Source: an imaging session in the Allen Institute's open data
# At rest, one grating orientation most readily sets a cortical neuron's inputs pulsing

The excitatory synapses on the visual cortical neuron described here usually took turns. As a striped pattern drifted across the screen, each released glutamate at its own moment, and their sum was fairly steady. Sometimes that arrangement collapsed. Synapses on all the imaged branches began releasing together, about five times a second, with deep lulls between pulses.

Rhythms near 5 Hz are well known in mouse visual cortex. The surprise is what set this one off. When the mouse was at its stillest, gratings drifting along one axis triggered it on 11 of 11 trials, and all other gratings on only 4 of 29. When the mouse was moving, it was almost absent. This is one neuron in one animal, and the preference rests on few trials.

## The cell and the experiment

Pyramidal neurons in layer 2/3 of primary visual cortex collect thousands of excitatory inputs, from layer 4, from their neighbours, from the thalamus and from other cortical areas. They fire sparingly, so their spikes reveal little of what they receive. A fluorescent glutamate sensor on the cell's surface shows the input directly. The one used here, iGluSnFR4f, is fast and sensitive enough to report release at single synapses (Aggarwal et al., 2025, Nature Methods).

The cell lay about 250 µm deep, according to the experimenter's notes, in a male mouse three and a half months old. Its position and radiating branches suggest a layer 2/3 pyramidal neuron and its basal dendrites. A two-photon microscope followed ten stretches of dendrite in two planes 22 µm apart, along with a strip through the cell body. A red calcium sensor was imaged at the same time.

The dendrites carried 423 glutamate release sites. Close neighbours share light, so these probably represent fewer synapses. "Summed input" below means the average over all sites, and response sizes are percentage changes in fluorescence. The much brighter green signal of the cell body barely responded to gratings (0.1%), so it serves as a rough control for optical artefacts.

For about 20 minutes the mouse watched full-screen gratings, with no task. Each drifted at two cycles per second for 2 s, followed by 1 s without a grating. Eight directions and a blank were each shown 40 times.

The mouse stood on a running disc, but no speed, pupil or eye record was available. Movement is inferred from the brain itself, which either lay quiet or shook and shifted by about 2.5 µm. By this measure the mouse was moving 78% of the time, in agreement with the experimenter's remark that it moved a lot.

## Stillness and one orientation favour a 5 Hz rhythm

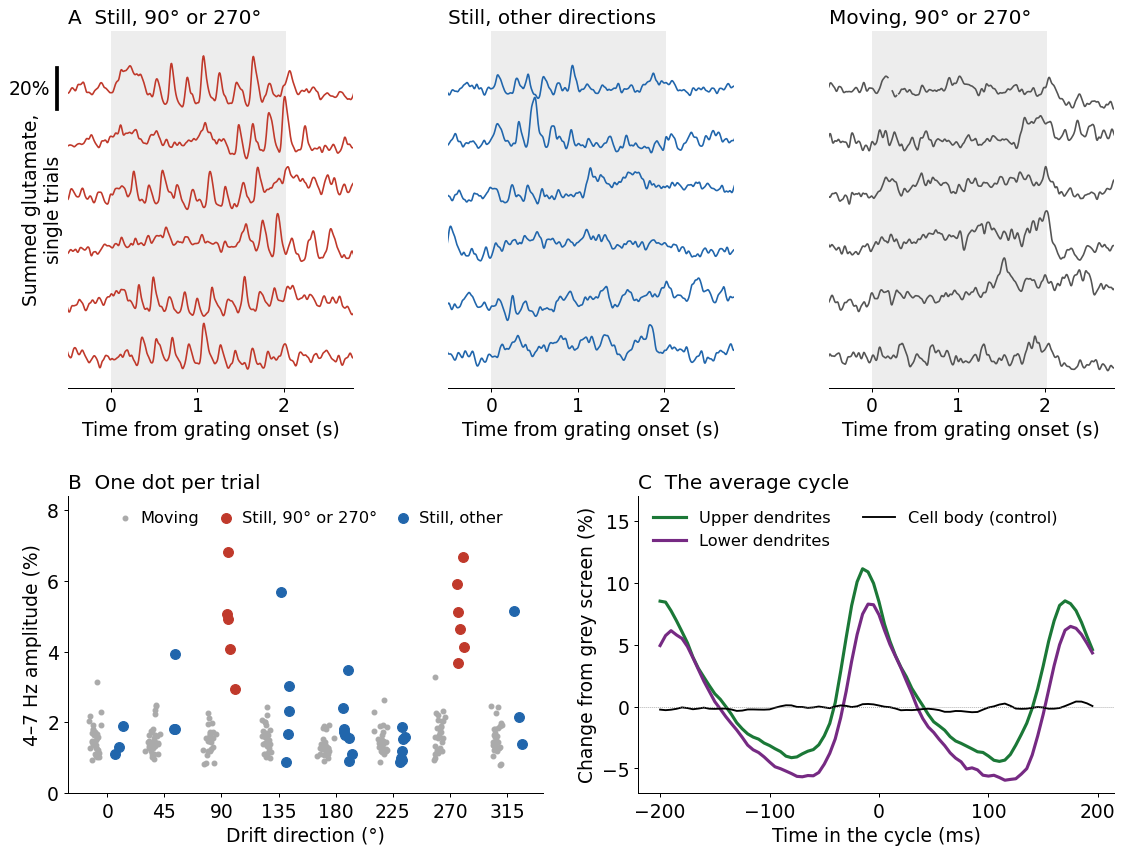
The summed input broke into clear rhythm 24 times. Bouts lasted a median of 1.0 s and kept to a narrow frequency near 5.3 Hz, which is not a multiple of the grating's 2 Hz. They typically began about 0.3 s after a grating appeared. In the still mouse they filled 15% of the time with a grating on the screen and 2% of the time without one. In the moving mouse they filled less than 1%.

The most effective gratings drifted at 90° or 270°, which are the same stripes moving in opposite directions (panels A and B). In the still mouse they produced a median rhythm amplitude of 4.9%, against 1.7% for the other directions. The difference among the four axes exceeded shuffles (p < 0.001) and appeared in both planes and both halves of the session. In the moving mouse the same two gratings produced only 1.6%, much like the others.

The preference does not seem to be an accident of the mouse's state. The 11 trials came from 11 separate rests, and the input was no more rhythmic before them than before other still trials. Eight rests contained both kinds of grating, and in all eight the 90° and 270° gratings gave the stronger rhythm. Nor was the rhythm made by tissue motion. The brain moved less than 0.1 µm in step with it, and the cell body's fluorescence stayed flat (panel C).

The preference was far from absolute. Each of the other three axes sometimes evoked the rhythm, at nearly the same strength. With a looser definition of stillness, it appeared on 13 of 23 trials of the favoured axis and 10 of 68 others, and trials that were only partly still showed no clear preference (2 of 16 against 5 of 38). Over the whole session, regardless of movement, the favoured axis evoked it about four times as often as the rest, on 14 of 80 trials against 10 of 240.

Other work has described visually evoked 3–5 Hz swings of membrane potential in these circuits, in aroused as well as quiet mice (Einstein et al., 2017, Journal of Neuroscience). Such rhythms have been tied to the loop between thalamus and cortex (Nestvogel and McCormick, 2022, Neuron), although a form induced by visual familiarity appears to arise outside the thalamus (Zimmerman et al., 2025, Current Biology). One possible mechanism here is that thalamic cells, less depolarised at rest, fall into cycles of inhibition and rebound firing.

The orientation preference is harder to explain. Gao, Lim and Chubykin (2021, Journal of Neuroscience) found that the familiarity rhythm could be recruited by all directions. One guess is that this orientation engages inhibitory feedback to the thalamus unusually well. Another is that it drives the eyes differently from the other gratings.

## The rhythm regroups excitation and adds none

The pulses involved most of the imaged input, although some may be glutamate spreading from nearby synapses. Of the 423 sites, 284 reliably rose and fell with the sites in the other plane, and only two ran in opposition. All ten stretches of dendrite pulsed within about 10 ms of the common beat.

Each pulse carried the summed input 8–11% above its resting level, roughly three times the steady 3.4% that gratings otherwise produced in the still mouse. Between pulses the input fell 4–6% below the resting level, although the grating was still on the screen. Pulses and lulls cancelled, so that during a bout the dendrites received about as much glutamate as they did with no grating at all. Over whole trials, the 90° and 270° gratings raised the input by 1.5% at rest and 3.8% during movement. For the other directions, rest made little difference (3.9% against 4.4%).

The pulses still said something about the stimulus. Sites pulsed nearly twice as strongly under their best grating as under their worst, with amplitudes of 8.2% and 4.5%. What suffered was their tracking of the passing stripes. On rhythmic trials this fell to 45% of its strength in the moving mouse, whereas on other still trials it held at 84%.

The lulls show that excitation is withdrawn on every cycle. Local inhibition of this one cell could not easily produce that, because the glutamate comes from other neurons. The presynaptic cells are probably falling quiet together, with tuned cells firing in the windows that remain. Such gating could contribute to the reduced visual responsiveness that Einstein and colleagues reported during these oscillations.

## Every long branch hears every orientation

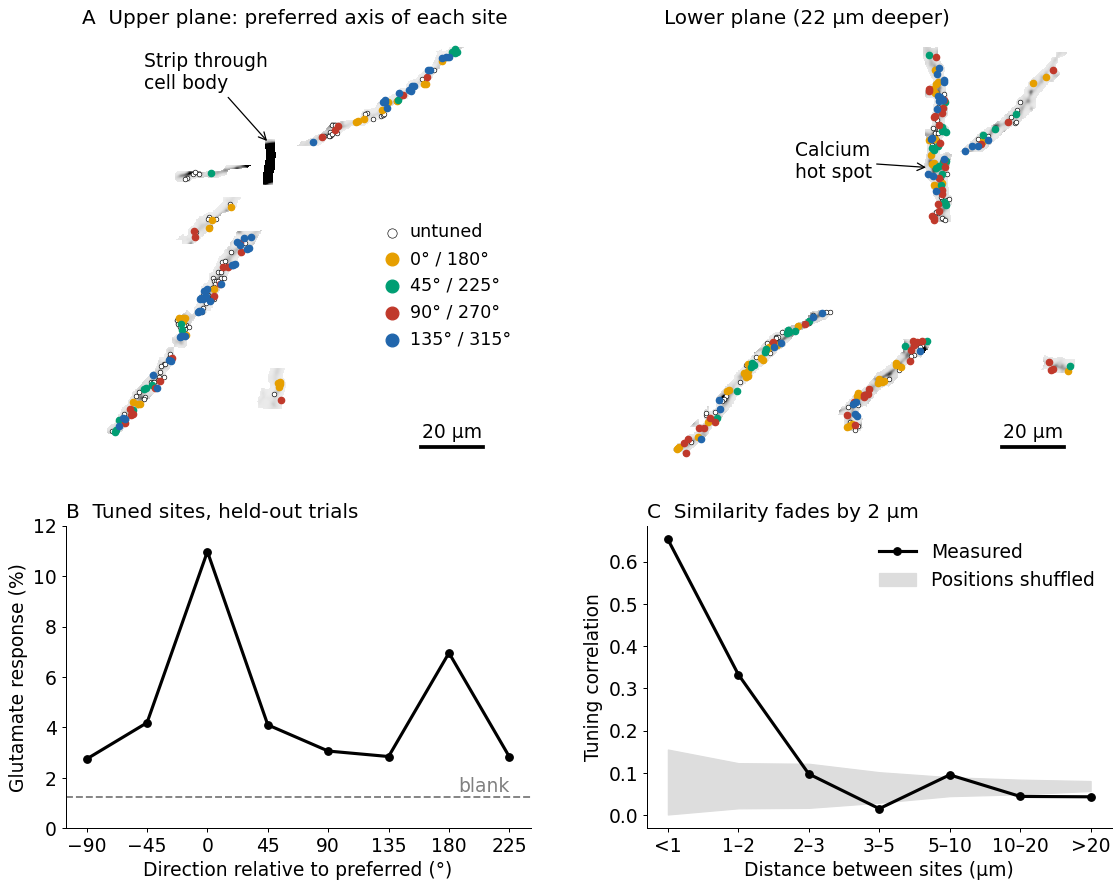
Individual sites were selective, as expected in this cortex. Direction mattered at 274 sites (65%), or about 170 when each trial is measured against its own noisy baseline. Their tuning was stable between the two halves of the session (median correlation 0.72). On trials not used to choose the preference, they gave 11% to their best direction, 7% to its opposite and about 3% at right angles (panel B).

Judged by the centre of each tuning curve, the four axes were preferred by 74, 51, 70 and 79 sites, and each of the five well-sampled branches carried all four (panel A). Judged by the largest response, however, two-thirds of tuned sites favoured an oblique axis and only 15% the axis that brought on the rhythm. The summed input was likewise larger for oblique gratings than for the other four directions, 5.0% against 3.4%, a bias that could come from the circuit or the display.

The rhythm's favoured axis therefore gave this cell no extra drive, and the preference probably belongs to the wider network. That axis did stand out in one way. In the moving mouse it left the smallest 2 Hz ripple in the summed input, 0.3% against 1–2% for the others. A network only weakly paced by the stripes might be freer to fall into its own beat, but this is a guess.

Sites less than 1 µm apart had nearly the same tuning (correlation 0.65). The likeness fell to 0.33 at 1–2 µm and to 0.10 or less beyond that, close to the 0.05 between different branches (panel C). Each site is itself about 1 µm wide, so shared light or spreading glutamate can explain the close pairs. The two long upper branches leaned towards the 135°/315° axis, but differences between branches were not reliable once close neighbours were counted only once. These dendrites seem to mix inputs with little regard to orientation, as is generally found on mouse cortical dendrites.

## Synapses follow the stripes, each at its own phase

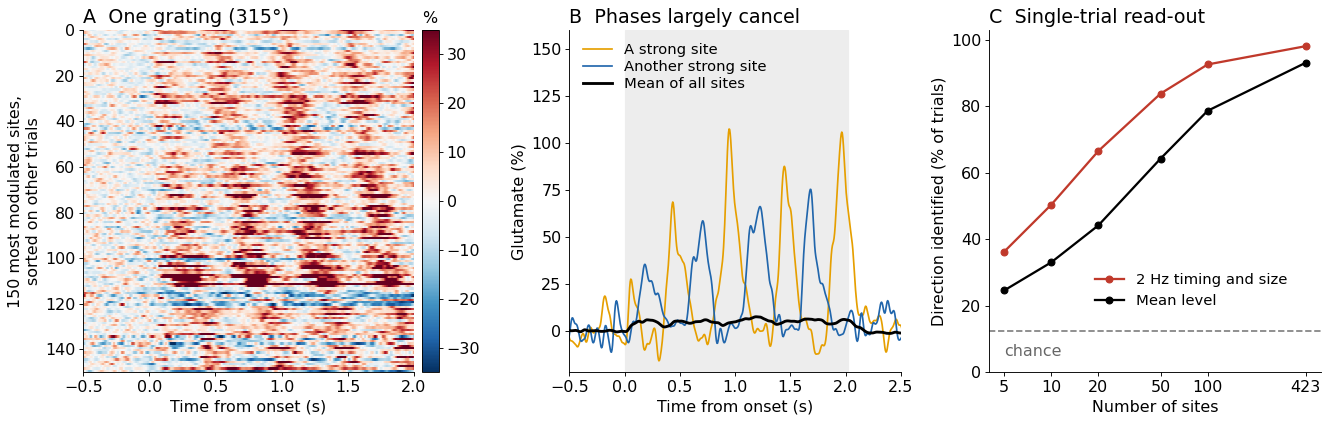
Timing was detectable at more sites than tuning. At 401 sites (95%), release rose and fell in step with the grating's 2 Hz cycle, and none did so during blanks. Almost all kept this locking after the signal common to their plane was removed, which argues against stray light from the screen.

Different sites peaked at different moments, together covering the whole half-second cycle (panel A). Their modulations therefore largely cancelled, from a root-mean-square amplitude of 6.0% at single sites to 1.3% in the sum. Panel B shows two of the strongest sites alternating. This is the opposite of the 5 Hz state, in which the sites add up.

The 2 Hz pattern across sites identified the direction on 98% of held-out trials, and the pattern of mean levels on 93%, where chance is 12.5%. With only 20 sites the figures were 67% and 44% (panel C). The summed input managed just 15% from its mean level and 32% from its remaining ripple. The advantage of timing depends partly on each grating repeating with the same phase, which natural scenes would not do.

Strong phase locking is the signature of neurons with separate light and dark regions in their receptive fields, such as thalamic cells and cortical simple cells. At about a third of tuned sites the modulation exceeded the rise in mean level, the usual mark of a simple cell. A good part of this neuron's input probably comes from such cells, with fields at slightly different positions. Most of the information about direction lies in which synapses are active and when. To be sharply selective, the cell would have to weight them unequally, exploit their coincidences, or rely on inhibition and a high threshold.

## A few inputs announce that the grating has gone

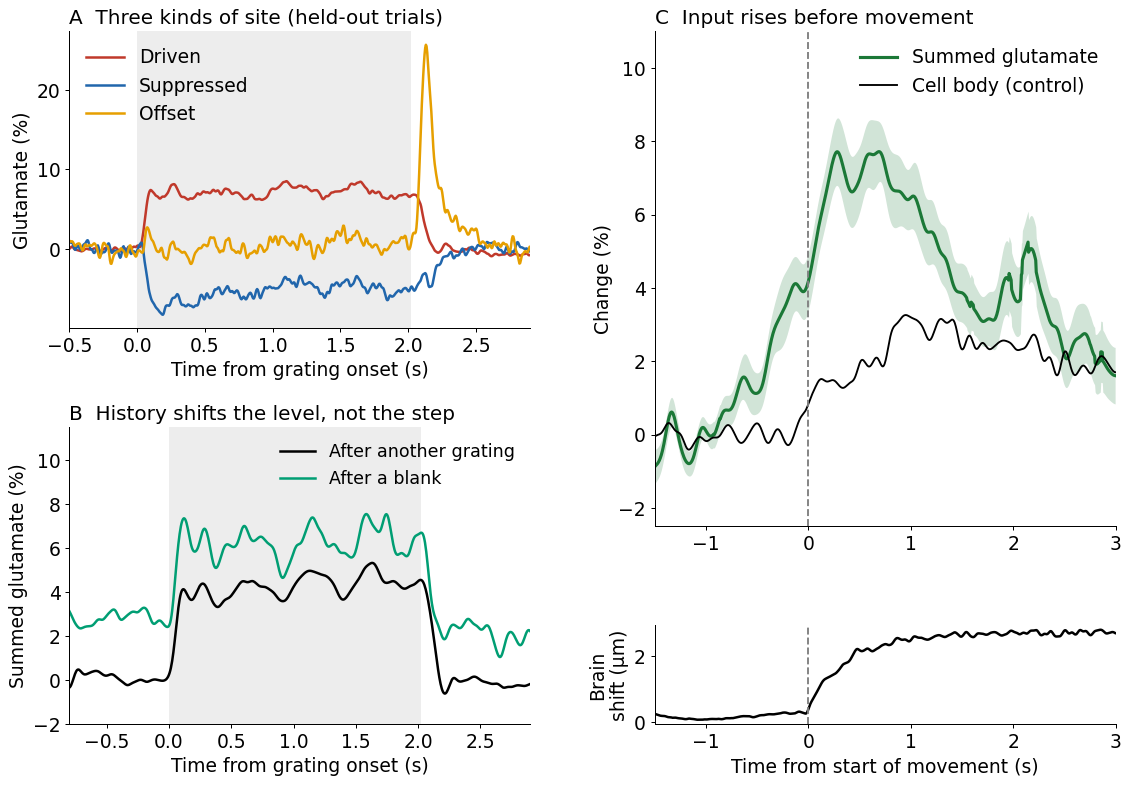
The summed input reached half its initial peak 55 ms after a grating appeared and did not fade over the 2 s. It fell halfway back 90 ms after the grating ended. Compared with the preceding gap, gratings raised release at 311 sites, but they lowered it at 44, by about 5% on held-out trials (panel A). These suppressed sites were evidently releasing glutamate beforehand.

A small set of 15 sites, in 11 separate spots, gave a sharp burst when the grating vanished. Their average peaked at 27% about 115 ms after the offset, and four of them reached 55–72%. The burst followed all eight directions, varying less than twofold among them, and was absent at the end of blanks. As a group these sites barely changed their release during the grating itself.

The neuron thus receives a brief, weakly tuned signal that the pattern has ended, just as most of its visual excitation drains away. The axons responsible may come from cells that rebound from inhibition or respond to a loss of contrast. Their origin cannot be seen here.

## The previous grating leaves little specific trace

Synapses that had just been strongly driven might be expected to respond less to the next grating. Any such effect was small. Their release during the next grating changed by only 2 ± 2% of their earlier tuned response. About 7% of that response lingered in the gap, so the step up from the gap was slightly smaller, by 4 ± 2%. Strong depression specific to those synapses apparently did not outlast the 1 s gap, although immediate repeats of one direction were not tested.

There was a general after-effect. Following a blank, the summed input stood 2.8 percentage points higher than following a grating, and it stayed raised through the next stimulus (panel B above). The initial step evoked by that stimulus was unchanged. Gratings may lower background firing in the network for several seconds. However, the cell body's fluorescence showed about 40% of the same shift, so part of it is probably optical, perhaps from changes in blood volume.

## Excitation rises before the mouse moves

The mouse began sustained movement from rest on 32 well-isolated occasions. The summed input started to climb about 0.4 s before the brain shifted (panel C above). In the last 200 ms it was 3.9% above its earlier level, after allowing for the visual response, and it rose on 27 of the 32 occasions. That is about as much as a grating adds. The cell body's fluorescence had changed by only 0.2% at that point.

The rise occurred with or without a grating on the screen, and it remained when starts preceded by the rhythm were left out. With a more cautious estimate of when movement began, it was smaller but still present, at 2–3% (p = 0.001). The input reached about 7% in the first second of movement and then subsided. By two and a half seconds it was hardly distinguishable from the 2% brightening that movement also caused in the cell body. The surge around the start is therefore credible, whereas a lasting increase during movement is not established.

Arousal and locomotion are known to raise activity in the visual thalamus and cortex. Here part of that change seems to reach the dendrites as glutamate, ahead of any large movement. It could come from an aroused thalamus, from motor-related feedback, or from neighbouring cells released from inhibition. Small preparatory movements of the eyes or body could also have gone undetected.

## The cell body said little

For all this input, the cell body gave only about eight detectable calcium transients in the 17 minutes recorded from it, and no direction preference (p = 0.49). Its red signal was weak and contaminated by the green sensor, so single spikes could easily have been missed. The cell may have been nearly silent, as many layer 2/3 neurons are under gratings, but its output tuning remains unknown.

One branch did show about 75 large calcium transients that were absent from the cell body, which at first suggests local dendritic spikes. Yet 90% of that signal came from within 2 µm of one bright round spot, marked on the map above. The spot tripled in brightness while the rest of the branch changed by only a few percent. It is most likely another neuron's dendrite crossing the plane, and it gives no evidence that this cell's branches spike on their own.

The session therefore describes what the neuron is offered. During movement it receives a steady, mixed stream in which each synapse reports the stripes at its own phase. At rest, gratings, and one orientation above all, can turn that stream into synchronous volleys separated by lulls. Whether the volleys make the cell fire more or less would take a recording of its voltage to decide.

